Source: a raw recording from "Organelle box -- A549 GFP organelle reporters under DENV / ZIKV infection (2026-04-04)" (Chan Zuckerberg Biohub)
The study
An imaging collection of live A549 human lung adenocarcinoma cells. Each well carries one GFP-tagged organelle marker (LAMP1, GOLGA2, NCLN, EDC4, PNPLA2, RPL36 or PEX3) and is uninfected, Dengue-infected or Zika-infected, so that organelles can be compared across conditions over time.

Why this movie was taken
It is one of 9 fields from the single Zika well (A6) with the PNPLA2 marker; Dengue (A5) and uninfected (A4) wells were filmed alike. Fields of one well may overlap and are not independent replicates. Left: GFP-tagged PNPLA2, a lipid droplet marker, spinning-disk confocal, maximum projection that may not span the full cell depth; gamma 0.7, fixed contrast, brightest parts can saturate. Right: label-free phase of the same field, one plane. Scale 0.352 µm per pixel. Only 5 frames, at 0, 6, 12, 18 and 24 h after the first; filming began a few hours after virus was added, dose not given. No channel shows which cells are infected. Cells may move, divide or detach unseen between frames. Bleaching, drift and focus are uncorrected. The field was not chosen for what it shows and may be uneventful.

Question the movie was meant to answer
Do the PNPLA2-GFP signal and the cells' number, shape or appearance in phase change over 24 h in a Zika-infected well, and if so, how and when?

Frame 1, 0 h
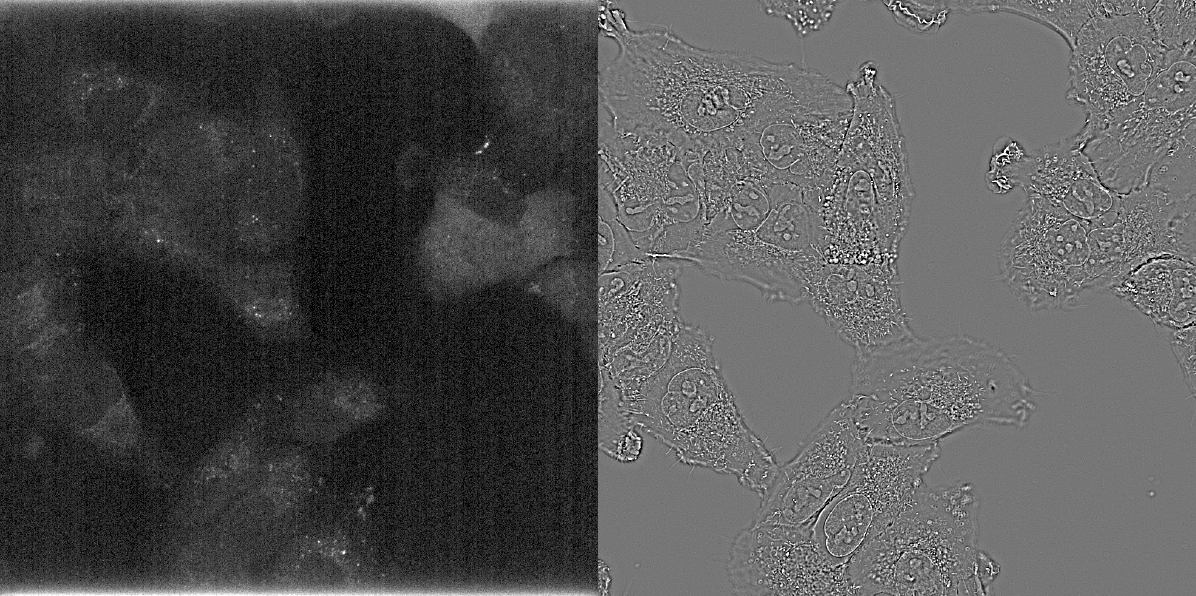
The A549 cells look like a healthy, subconfluent epithelial culture, with no clear virus-induced damage yet. They spread flat in islands separated by bare substrate and cover about 60% of the field. Most nuclei are oval with distinct nucleoli, and a few are notched or bilobed, which uninfected A549 cells also show. A few small, wrinkled bodies at island margins are probably retracted cell tips, dying cells or remnants, which ordinary cultures also contain.

PNPLA2 (ATGL) is the lipase that takes the first fatty acid off stored triglyceride. It moves between the ER, cytosol and lipid droplet surface, and ABHD5 activates it while G0S2 restrains it. Its location therefore reflects access to stored fat, though not enzyme activity. Here PNPLA2-GFP is mostly faint and diffuse, with sparse puncta, some clustered beside nuclei, that are probably droplets carrying the lipase. A patch in the right-hand island, probably two adjacent cells, has much stronger diffuse signal but few puncta, so expression varies between cells. Phase shows far more cytoplasmic granules than there are puncta; these probably include lysosomes and other vesicles as well as droplets.

In other work, flaviviruses remodel ER membranes for replication and use droplet lipids, but Zika's effect on droplets depends on the cell: they accumulate in neuroblastoma cells (PMC9992922) and shrink in Huh7 hepatoma cells (PMC9667116). The experiment asks whether Zika shifts PNPLA2 or injures cells over the next day. Virus has been present for hours, so this is not an uninfected baseline, and which cells are infected is unknown.

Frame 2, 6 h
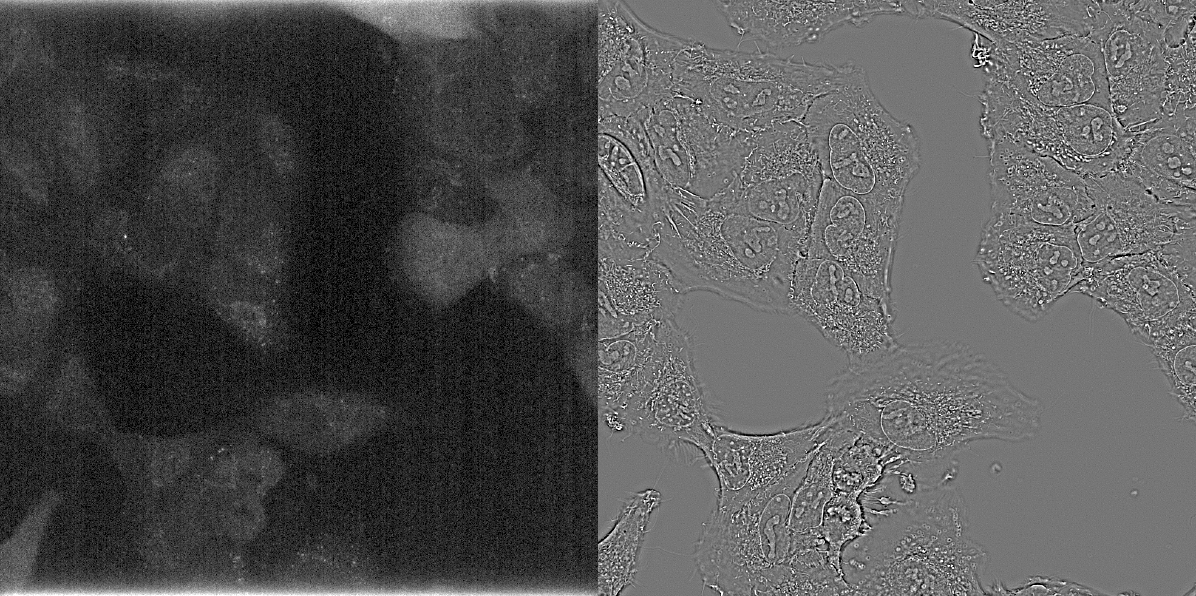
The culture stays mostly adherent and keeps spreading, with no field-wide injury. Cell cover rises from about 60 to 70% of the field, and the right-hand island fills out along its free edge, by migration, division or both; flat cells with distinct nucleoli still dominate. The exception lies in the lower island, where two neighbouring cells are now compact and sharply contrasted, with ragged margins, retraction fibres and small fragments beside them. Their equal size, mirror-like arrangement and lack of bright GFP clumps favour daughters respreading after an unseen division, although contraction before death remains possible; nothing links them to Zika specifically.

PNPLA2-GFP remains mainly diffuse, but bright puncta are only about a third as many, and the streak in the right-hand island is gone. Less lipase on droplets, or droplet consumption, could explain this, as could bleaching or a focus change, and puncta also become fewer in uninfected wells over these hours, so it is not evidence of virus-driven lipolysis. The bright diffuse patch persists, so the variation in expression seems stable over 6 h.

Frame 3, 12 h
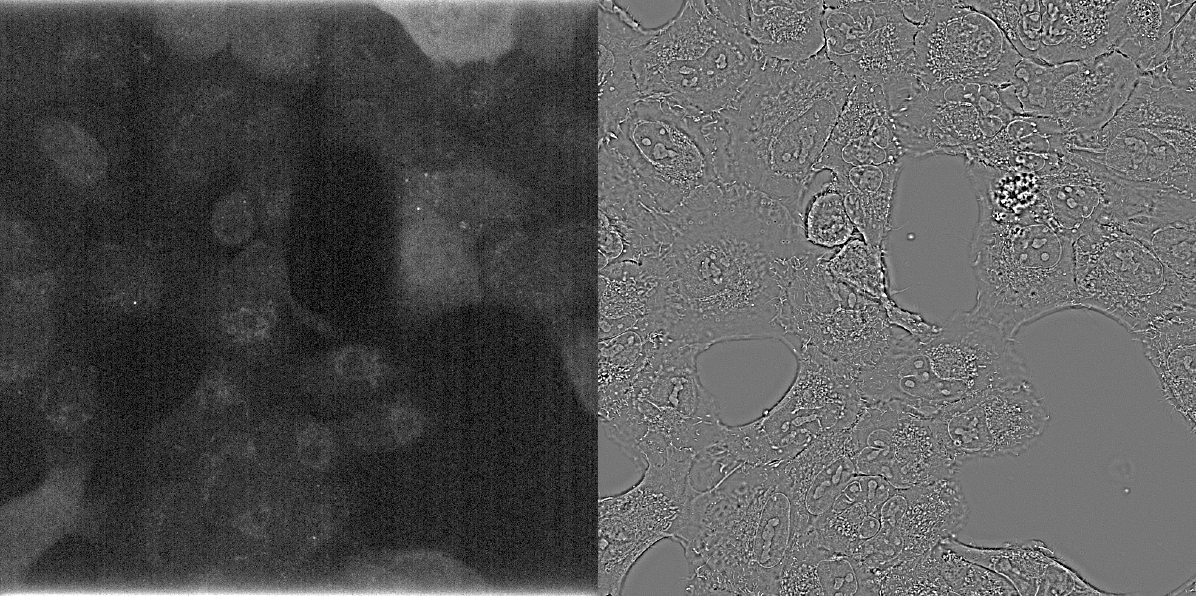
The epithelium is closing up: cells from the left and right islands now meet above and below a remaining gap, and cells cover about 84% of the field. Migration, spreading and unseen divisions probably all contribute. Flat cells with lobed nuclei now lie where the lower island's contracted pair stood, which favours respreading over loss. In the left island, two adjoining cells are newly compact and thick, and could be dividing or detaching.

Many nuclei remain oval, but more than before are deeply notched, C-shaped or multilobed, several of them cupped around a round, granule-rich zone. PNPLA2-GFP forms faint granular rings or clusters over such zones in the central and lower cells; one cell's cluster has been present since 0 h. In other work, Zika draws ER and cytoskeleton in around the nucleus (PMC10766649), and a crowded zone of this kind could dent it. Uninfected A549 cells also gather organelles beside nuclei and sometimes have lobed nuclei, and division errors or crowding could contribute, so infection remains unknown.

Damage remains local. At the right island's edge, a rounded body packed with coarse vesicles is probably a dying cell, and a few bright puncta lie in or near it, so these need not be lipase on droplets.

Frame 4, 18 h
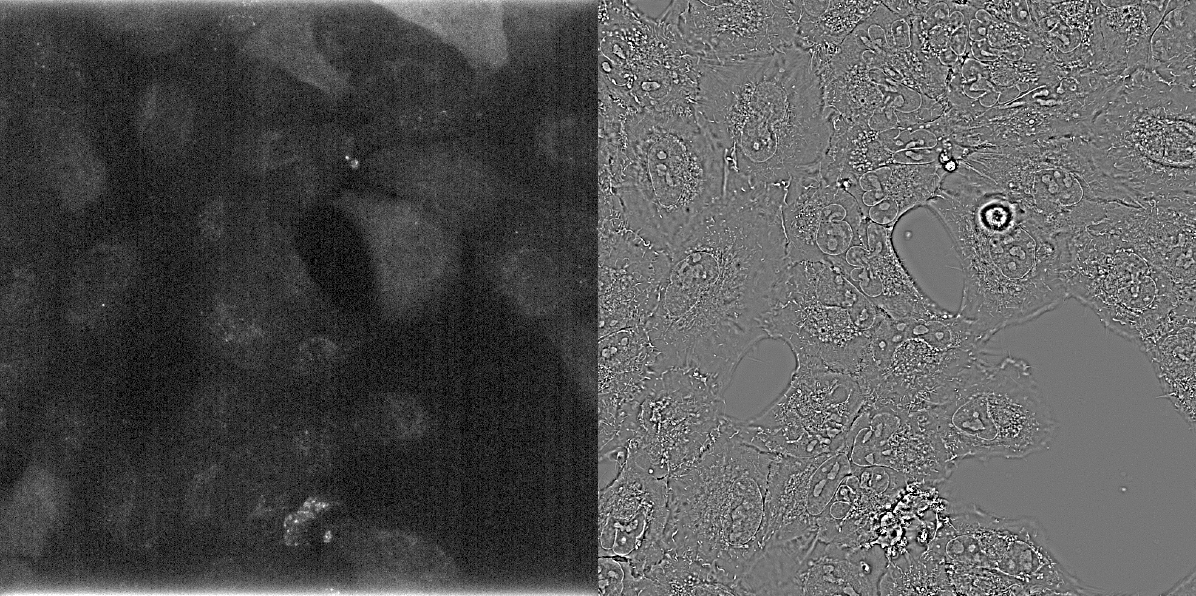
The epithelium keeps closing, more slowly, while individual cells die within it. Cells bordering the central and lower-left gaps have advanced, narrowing both, and the formerly narrow cell at the lower edge now seems to have spread flat. The left island's compact cells are no longer evident; flat cells with bilobed or multilobed nuclei lie there, favouring respreading, possibly after division, over detachment. Multilobed nuclei are now conspicuous from there up to the top of the field, several wrapped around granular organelle zones. Zika, faulty division and crowding could each deform nuclei this way.

A newly collapsed cell in the lower island has become a ragged mass of coarse vesicles, probably dying. Bright GFP-channel clumps coincide with it, so they more likely reflect condensed cytoplasm, trapped GFP or autofluorescence than lipase recruited to healthy droplets. The earlier vesicle-packed body is gone from its place; small signal-bearing fragments and a refractile round body without clear signal lie nearby, perhaps its remnants.

Among living cells, perinuclear PNPLA2-GFP clusters persist but look fainter and no more widespread, so there is no clear progressive redistribution. Zika could contribute to these deaths, but ordinary turnover could too.

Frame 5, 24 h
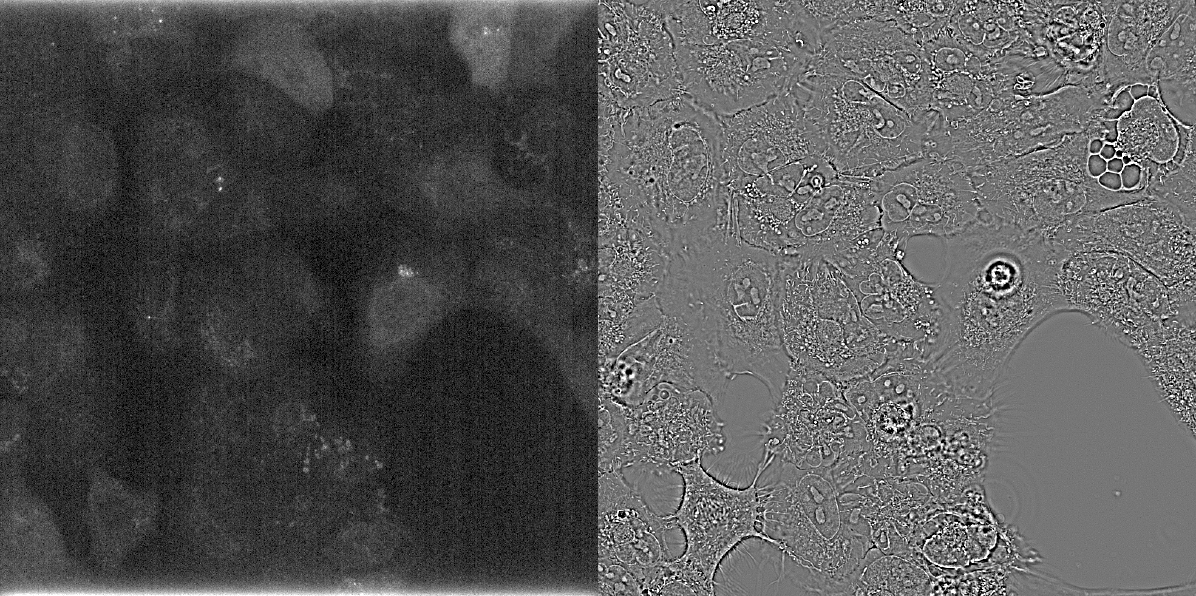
Gap closure stalls, and local contraction and injury take over. Neighbours still narrow the central gap, but the lower island retreats from the large gap, leaving ragged margins, while a lower-left cell pulls into a concave shape anchored by thin retraction fibres and bare gaps open around it. Total cover therefore stays near 87%. Coarse, vesicle-packed cells or bodies now appear in several places, including around the strongly expressing cell at the upper right, which looks contracted. Many flat cells still have notched or multilobed nuclei.

A cell in the right island has filled within 6 h with clear vacuoles, roughly 4 to 9 µm across, packed around a granular, round-edged centre that probably includes its nucleus. PNPLA2-GFP is excluded from them, leaving only weak strands along their inner side, so they are probably not giant droplets coated with lipase. Zika causes ER-derived vacuolation and paraptosis-like death in other cells (PMC6971992), making infection a plausible cause here, but swollen endolysosomes or generic dying could look similar.

The collapsed cell's GFP clumps are gone; scattered puncta now overlie vesicle-rich material nearby, perhaps its remnants. The refractile body, or a similar one, now carries signal. PNPLA2-GFP in flat cells remains faint with perinuclear clusters, so most new bright puncta accompany damage, not a shared shift onto droplets.

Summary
These A549 cells behave as a growing epithelial sheet that later loses individual cells. At 0 h, flat cells form separate islands covering about 60% of the field. By 12 h the islands have joined and cover reaches about 84%; it then levels off near 87% at 18 and 24 h. Spreading, migration and probably unseen division drive this: the compact pairs seen at 6 and 12 h are later replaced by flat cells, so they more likely respread after division than died. From 12 h more nuclei are deeply notched or multilobed, several cupped around granule-rich zones. Death is local: a vesicle-packed body at 12 h and a collapsed cell at 18 h. By 24 h, the margin of the lower island has retracted, one cell hangs on thin retraction fibres, and another contains large clear vacuoles. Most cells still lie flat.

PNPLA2 releases fatty acids from stored triglyceride, and its location depends on droplet supply and on partners such as ABHD5. PNPLA2-GFP stays mostly faint and diffuse. Granular perinuclear clusters are clearest at 12 h and fainter at 18 h. Most bright puncta at 18 and 24 h lie with damaged cells or debris, so they are weak evidence of lipase moving onto droplets.

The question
Partly answered. Cell coverage clearly rises between 0 and 12 h, and more nuclei are visible, although immigration and division cannot be separated. Appearance in phase changes: lobed nuclei become conspicuous at 12 and 18 h, dying cells or bodies appear at 12 and 18 h, and the most widespread injury, including vacuolation, comes at 24 h. PNPLA2-GFP shows no sustained, field-wide redistribution; bright puncta fall after 0 h, as they also do in some uninfected fields, the 12 h perinuclear clusters are modest, and later bright puncta mainly mark damage. Bleaching and focus limit judgement of its dimming.

Compared with three fields of the uninfected well, spreading, vesicle-packed dying bodies and some lobed nuclei are not specific to the Zika well. Large clear vacuoles are the best candidate: vacuolated cells appear at 24 h here and in two other Zika fields, and in none of those three. With one well per condition and infected cells unidentified, the movie still cannot attribute any change to Zika.

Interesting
1. One right-island cell fills with clear vacuoles between 18 and 24 h. PNPLA2-GFP is excluded from them, with weak strands along their inner side. This could be Zika-linked ER swelling or swollen endolysosomes; giant droplets seem less likely. The vacuolation is clear, its cause uncertain. Test with viral envelope staining, ER and LAMP1 markers, a neutral-lipid dye and frequent imaging.

2. From 12 h, several nuclei curve or split into lobes around a granular zone, and PNPLA2-GFP rings overlie some of these zones. Perinuclear membrane and cytoskeleton gathered by Zika might dent the nucleus, but faulty division or crowding might also lobe it, and one uninfected field contains lobed nuclei too. Confidence in the shape is high, in the cause low. Test by scoring nuclear shape against viral envelope staining, with an ER marker, in infected and uninfected wells.

3. Strongly expressing cells often show diffuse signal with few puncta, while dim cells show perinuclear clusters. Abundant lipase might deplete its own droplets, or diffuse signal might hide puncta. Confidence is low, and the upper-right bright cell has puncta at 24 h. Compare droplet content with expression per cell, using a lipid dye and catalytically inactive PNPLA2.

4. A refractile round body lies over or beside the signal-rich cell near the central gap at 18 and 24 h, carrying clear signal only at 24 h. It could be a corpse being engulfed by a neighbour, or adherent debris. Confidence is low that it is the same body. Test with z-stacks, annexin V and a pH-sensitive corpse label.

